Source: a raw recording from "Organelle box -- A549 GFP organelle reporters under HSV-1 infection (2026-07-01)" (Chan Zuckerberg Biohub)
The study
Live A549 human lung adenocarcinoma cells, each well carrying one GFP-tagged organelle marker, are left uninfected or given mCherry-tagged herpes simplex virus 1 (HSV-1) at MOI 3 and imaged on a spinning-disk confocal.

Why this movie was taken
It is one of 16 infected fields filmed with this marker; 9 uninfected fields from another well (A1) serve as controls. It was not chosen for what it shows and may be uneventful. Four panels show one field: top left, GFP-NPM1 (a nucleolus marker), maximum projection that may not span the full cell depth; top right, label-free phase reconstructed from brightfield, one plane; bottom left, the virus's mCherry, which fills infected cells, one plane; bottom right, Hoechst (DNA), one plane. Scale 0.351 µm per pixel. There are only 7 frames, at 0, 3, 6, 9, 12, 15 and 18 h after virus was added, so cells can move, divide or detach unseen between frames. Contrast is fixed, with gamma 0.7 on fluorescence; the brightest parts can saturate. Bleaching, drift and focus are uncorrected. Fields of one well may overlap and are not independent replicates.

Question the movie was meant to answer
No specific question is stated; broadly, do the NPM1 signal, DNA stain, cell shape and viral mCherry signal change over 18 h after virus addition, and if so when and in which cells?

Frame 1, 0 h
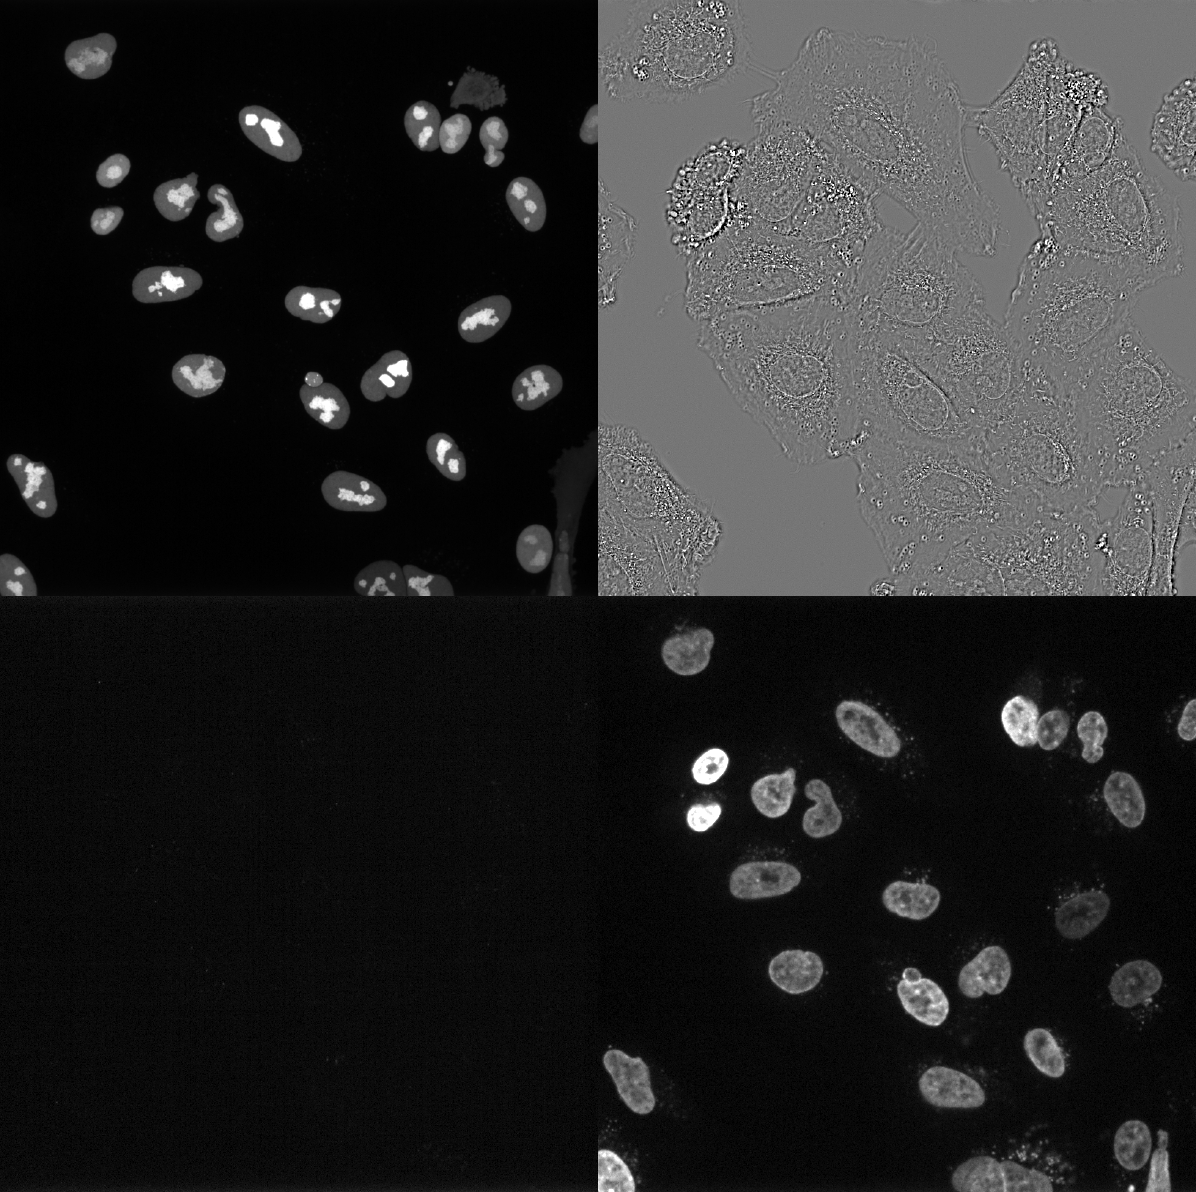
These A549 lung carcinoma cells are actively growing, and their nucleoli, the factories that make ribosomes, stand out through GFP-NPM1. NPM1 is a chaperone that concentrates in the outer granular component, where pre-ribosomal particles mature, and exchanges with a dilute nucleoplasmic pool. Both pools are visible: nearly every nucleus holds one to several bright, lobed nucleoli in a dimmer nucleoplasm, as expected of cells with busy rRNA synthesis. Two bodies are exceptions, with weak GFP-NPM1 outside any normal nucleus: one ragged and blebbed, one drawn out thin beside a compressed nucleus. They are probably dying or damaged, so cytoplasmic NPM1 is not in itself a sign of virus.

HSV-1 delivers its genome into this same nucleus. In other work, its replication compartments expand there, push host chromatin to the periphery and disturb nucleoli, while host transcription falls. The experiment asks whether, and in which cells, that happens here.

At 0 h the viral mCherry is at background; this does not exclude virus already bound or entering. Most cells are flat and spread, with textured Hoechst-stained chromatin filling oval nuclei. Some nuclei are lobed or carry a small bud, probably reflecting the cancer line's genomic instability. Two small, Hoechst-bright nuclei lie together in a compact, granular region, either recent daughters or stressed cells. These abnormalities predate any viral effect.

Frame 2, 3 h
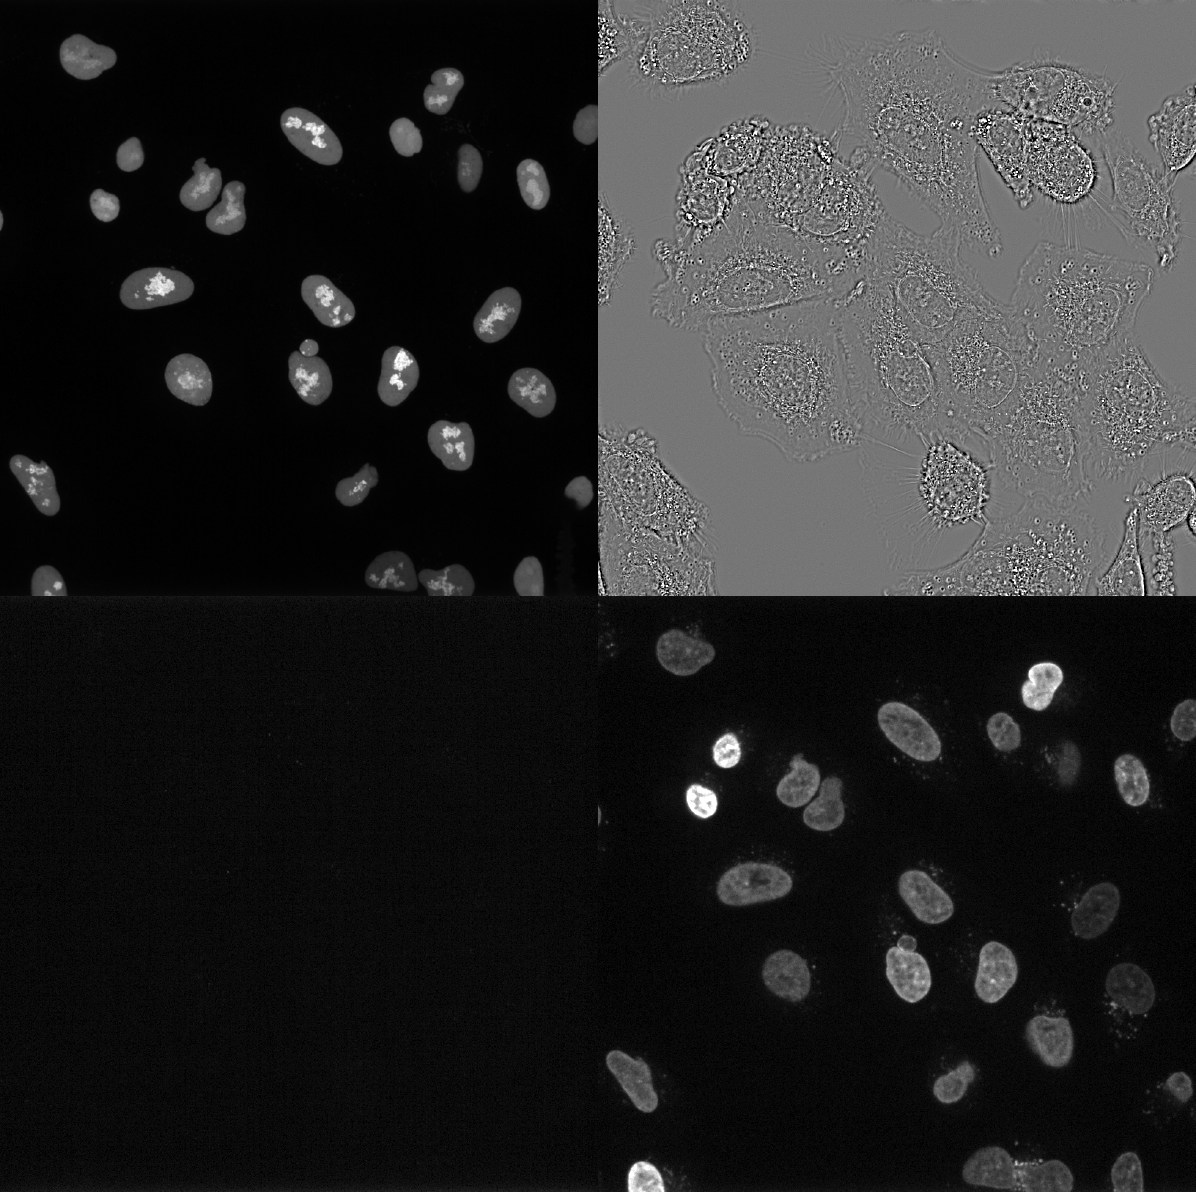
NPM1 is leaving the nucleoli across nearly the whole population, before any cell shows viral mCherry. The broad, smooth-lobed nucleoli of 0 h have become smaller, ragged clusters: in all 12 nuclei that could be matched, the share of the nucleus holding concentrated NPM1 fell, from about a third to a quarter. The nucleoplasm brightened only slightly, in most but not all of them. Redistribution therefore fits better than bleaching, which would dim both pools, though some NPM1 may also be lost or lie outside the projection.

Nuclei in uninfected fields keep their nucleoli over the same three hours (35 to 34% and 27 to 28%), whereas two other infected fields repeat the loss. Imaging light or Hoechst alone is thus an unlikely cause, and early infection the better one, since at MOI 3 most cells should receive virus and the reporter lags behind entry. In other work viral UL24 is enough to disperse NPM1 (PMC3019417); faltering rRNA synthesis could contribute.

Most cells remain spread with textured chromatin, so no replication compartment is evident. A few have contracted, including one that has rounded up on retraction fibres, with a small, budded nucleus. The two Hoechst-bright nuclei have also nearly lost nucleolar contrast. A similar bright pair in an uninfected field keeps strong nucleoli, so bright Hoechst staining alone does not explain their loss.

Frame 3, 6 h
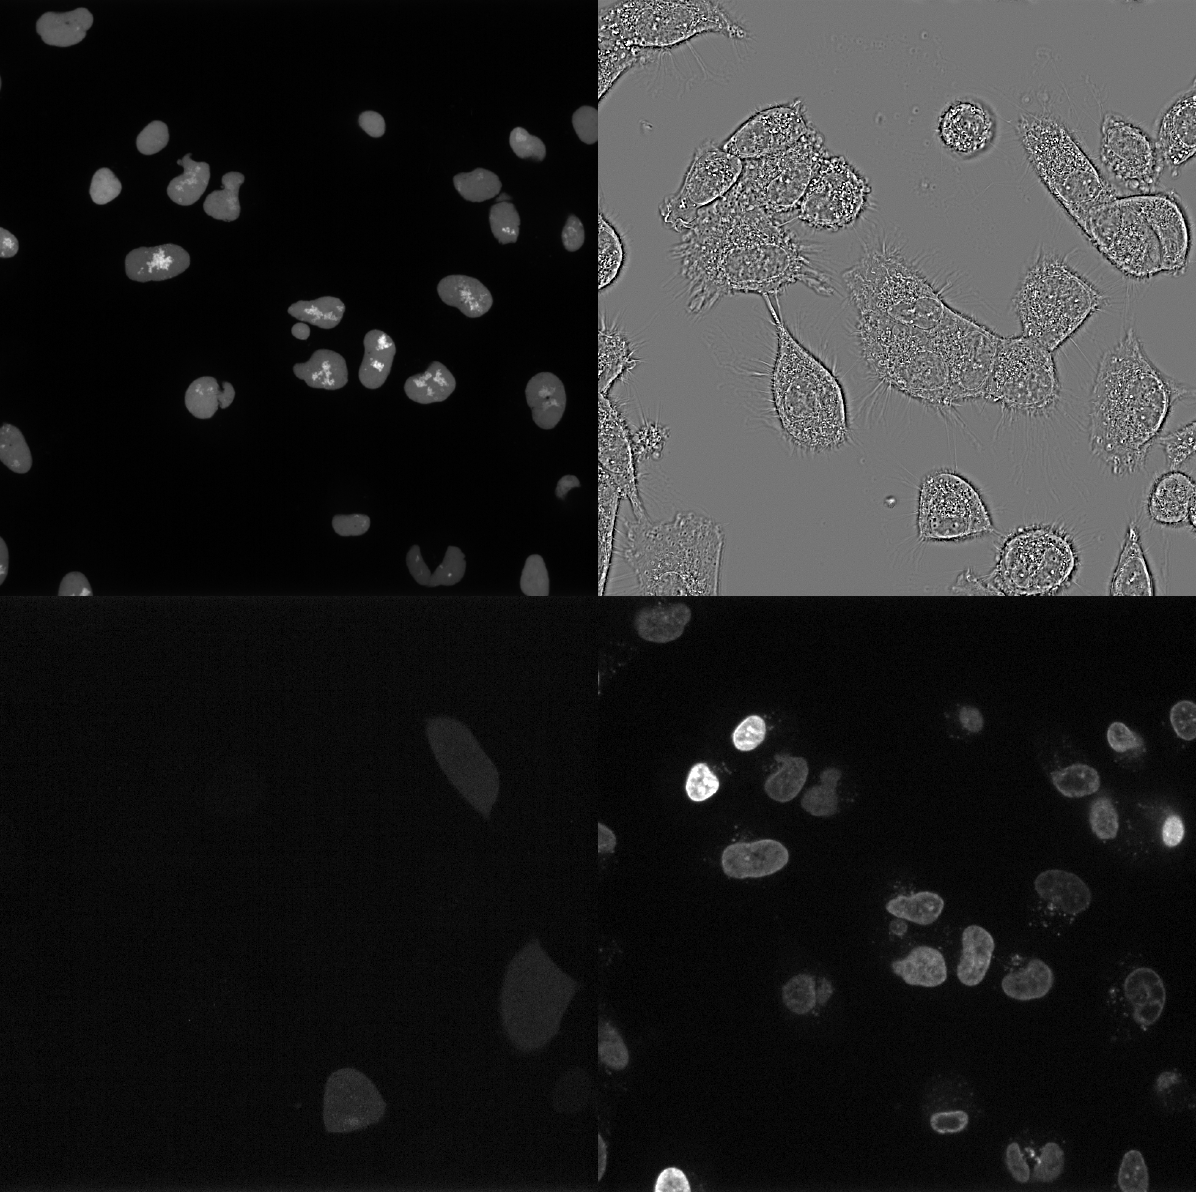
HSV-1 gene expression has now become detectable: viral mCherry rises faintly but clearly through cytoplasm and nucleus in three well-separated cells, and is weaker still in a fourth and barely above background in a fifth. In the three clear cells the nuclei are the first to look remodelled: Hoechst-stained DNA forms a rim around paler interiors, with a partition in one nucleus, as expected if viral replication compartments are displacing host chromatin (PMC6832731). NPM1 in these nuclei is almost evenly spread, with only faint nucleolar remnants. One of them is probably the cell that had rounded up at 3 h.

NPM1 loss is also deepening in many cells without detectable mCherry, although a central cluster keeps bright, ragged nucleoli and textured chromatin. These differences probably reflect unequal viral dose or timing, with the reporter lagging.

Most cells have pulled in from their neighbours, opening gaps spanned by retraction fibres, and one is now fully round. Uninfected cells do the opposite over the same six hours, staying flat and filling gaps, so a stress common to both wells does not explain the contraction. HSV-1 weakens adhesion and remodels the cytoskeleton in other work, which fits, even though most contracted cells lack detectable mCherry. The two Hoechst-bright nuclei remain bright and mCherry-negative, with essentially no nucleolar NPM1.

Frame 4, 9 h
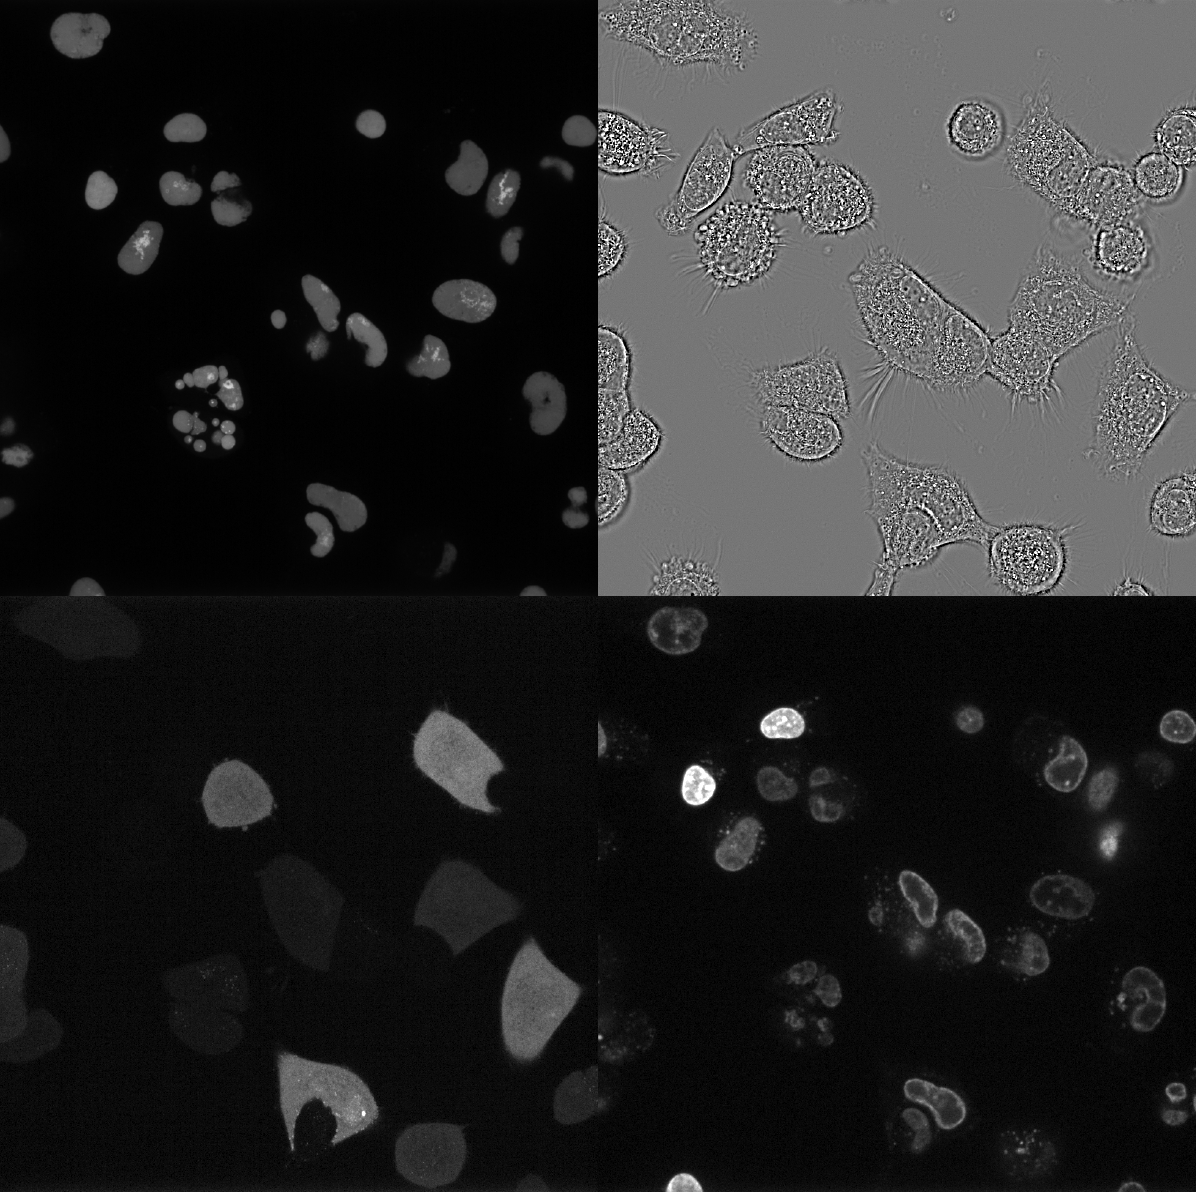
HSV-1 infection has moved from sparse, faint expression to strong reporter output in some cells and weak output in many. The three cells first clear at 6 h now carry several times more viral mCherry, a round cell barely detectable then has become bright, and about half of the nuclei now lie in mCherry-positive cells. The brightest cells have pale nuclear interiors behind Hoechst-stained rims and partitions, consistent with viral replication compartments displacing chromatin; NPM1 is largely dispersed there.

The central cluster that kept its nucleoli at 6 h is now losing them. Several nuclei have Hoechst rims and shrunken NPM1 patches although mCherry is faint or absent, so remodelling probably precedes detectable reporter. A dark cell embedded in a bright one keeps concentrated NPM1, indicating uneven progression.

The cell with a budded nucleus has become two faintly mCherry-positive bodies holding many small NPM1-filled nuclei, with a trace of NPM1 in the cytoplasm of the lower one. Catastrophic mitosis in an unstable cell would fit, since mitosis opens the envelope; apoptotic fragmentation is less likely because both bodies look intact.

The two Hoechst-bright cells have separated and spread. They remain attached and mCherry-negative, which argues against dying cells, yet their NPM1 is still diffuse.

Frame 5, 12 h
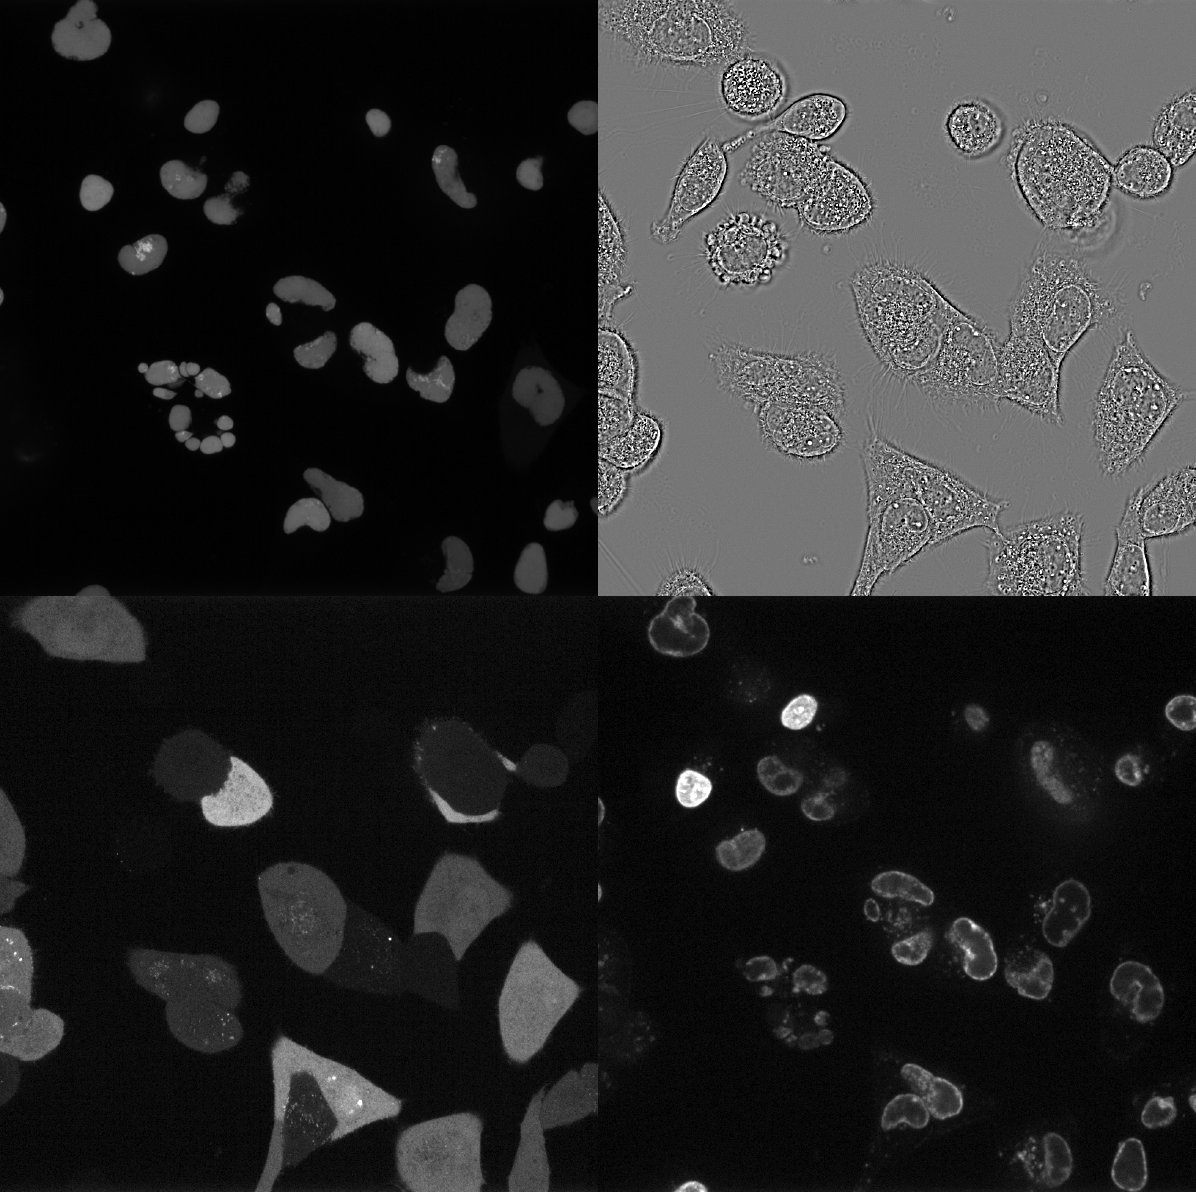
HSV-1 gene expression has spread to most cells. In the central cluster, nuclei that had Hoechst rims but little or no mCherry at 9 h now sit in mCherry-positive cells, supporting the idea that remodelling precedes detectable reporter. NPM1 there is mostly even, apart from short remnants. The embedded cell that lagged has followed: its nucleolar NPM1 has dispersed, its DNA forms a rim and weak mCherry has appeared.

The round mCherry-positive cell has respread, so rounding is not always terminal here. One strongly positive cell is visible only as crescents around a dim neighbour, probably from being overrun, engulfing it or collapsing; unseen steps leave this open. Another bright cell, still spread, now has faint GFP-NPM1 in its cytoplasm around a rimmed nucleus without nucleoli. Leakage from the nucleus is possible, and comparably bright cells without it argue against simple mCherry bleed-through. In uninfected fields most cytoplasmic NPM1 accompanies division, or nucleoli that remain intact, unlike here.

A blebbing cell keeps NPM1 patches and textured chromatin while its mCherry has only just risen above background, so it is probably an infected cell that lags. The two Hoechst-bright cells are still negative, and the multinucleated bodies remain intact.

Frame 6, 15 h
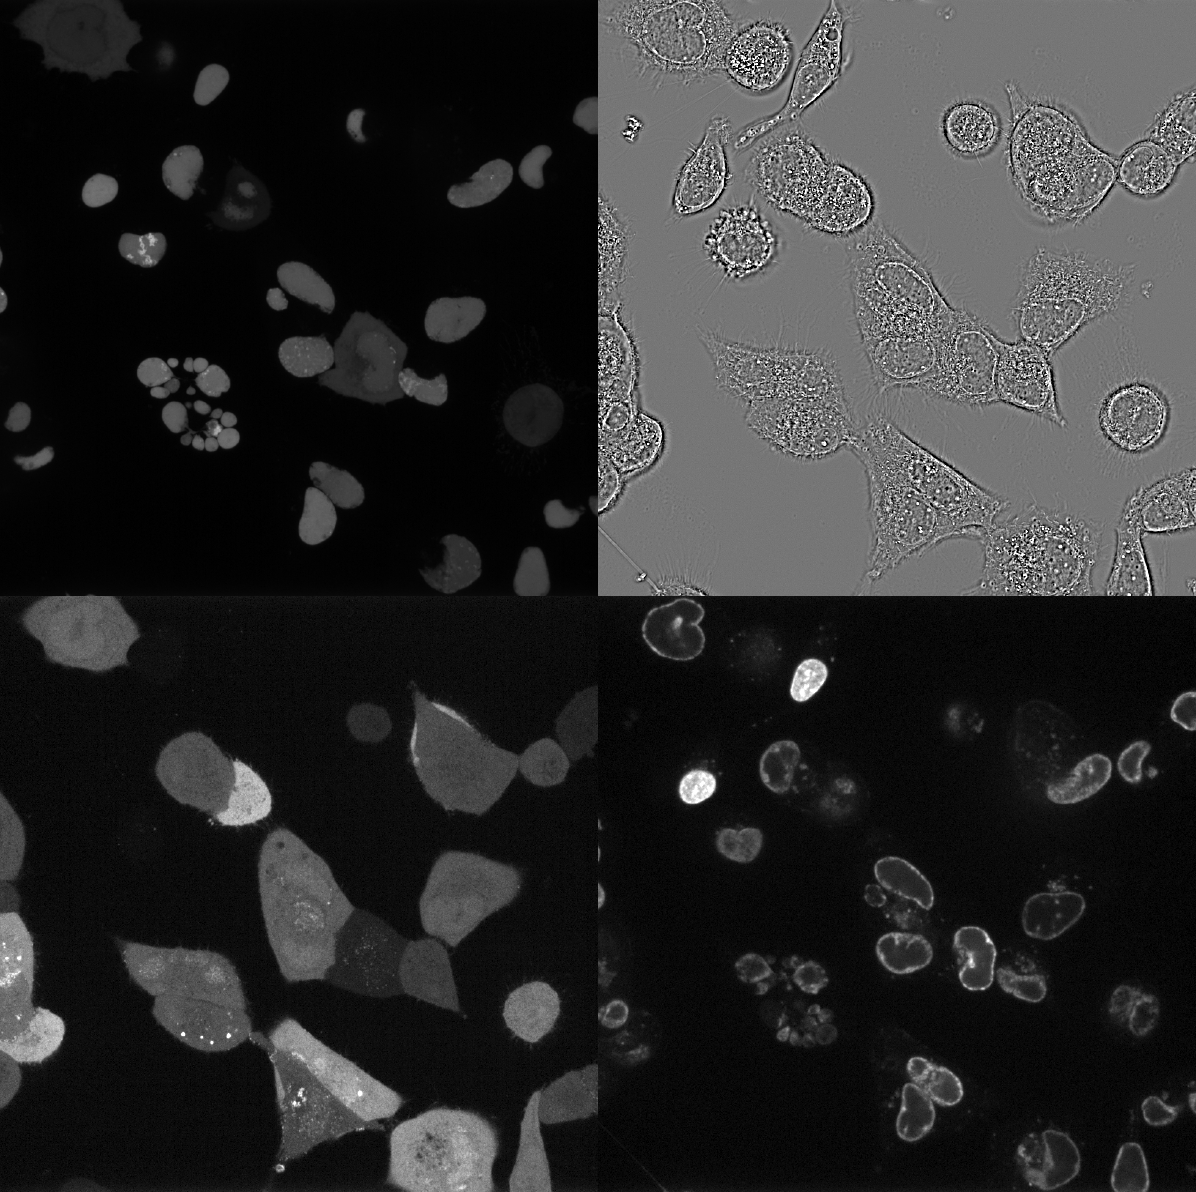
Late infection is now breaking the confinement of NPM1 to the nucleus. At 12 h one spread cell had faint cytoplasmic GFP-NPM1; now about four cells do, including the large cell at the upper edge, the bright partner of a dimmer cell and one in the central cluster, whose nuclei have dimmed as their cytoplasm filled. The central cell is among the weaker mCherry expressers, so bleed-through is unlikely. In the upper-edge cell the nucleus is already a fifth dimmer than the cytoplasm. Both this cell and the central one keep a continuous Hoechst rim, so chromatin stays organised while protein escapes, probably through faulty pores or local envelope rupture, both described late in HSV-1 infection (PMC6584977); altered transport is also possible. The first leaky cell has rounded up with NPM1 nearly even throughout and its Hoechst-stained DNA partly clumped, suggesting that barrier loss can precede rounding and chromatin decline.

Elsewhere viral mCherry keeps rising, including in the cell flanked by bright crescents and a small round cell that was near background. Several central nuclei have become fuller and smoother ovals, consistent with expanding replication compartments. The blebbing cell retains NPM1 patches without a DNA rim, although its weak mCherry is slowly rising; the two Hoechst-bright cells remain mCherry-negative.

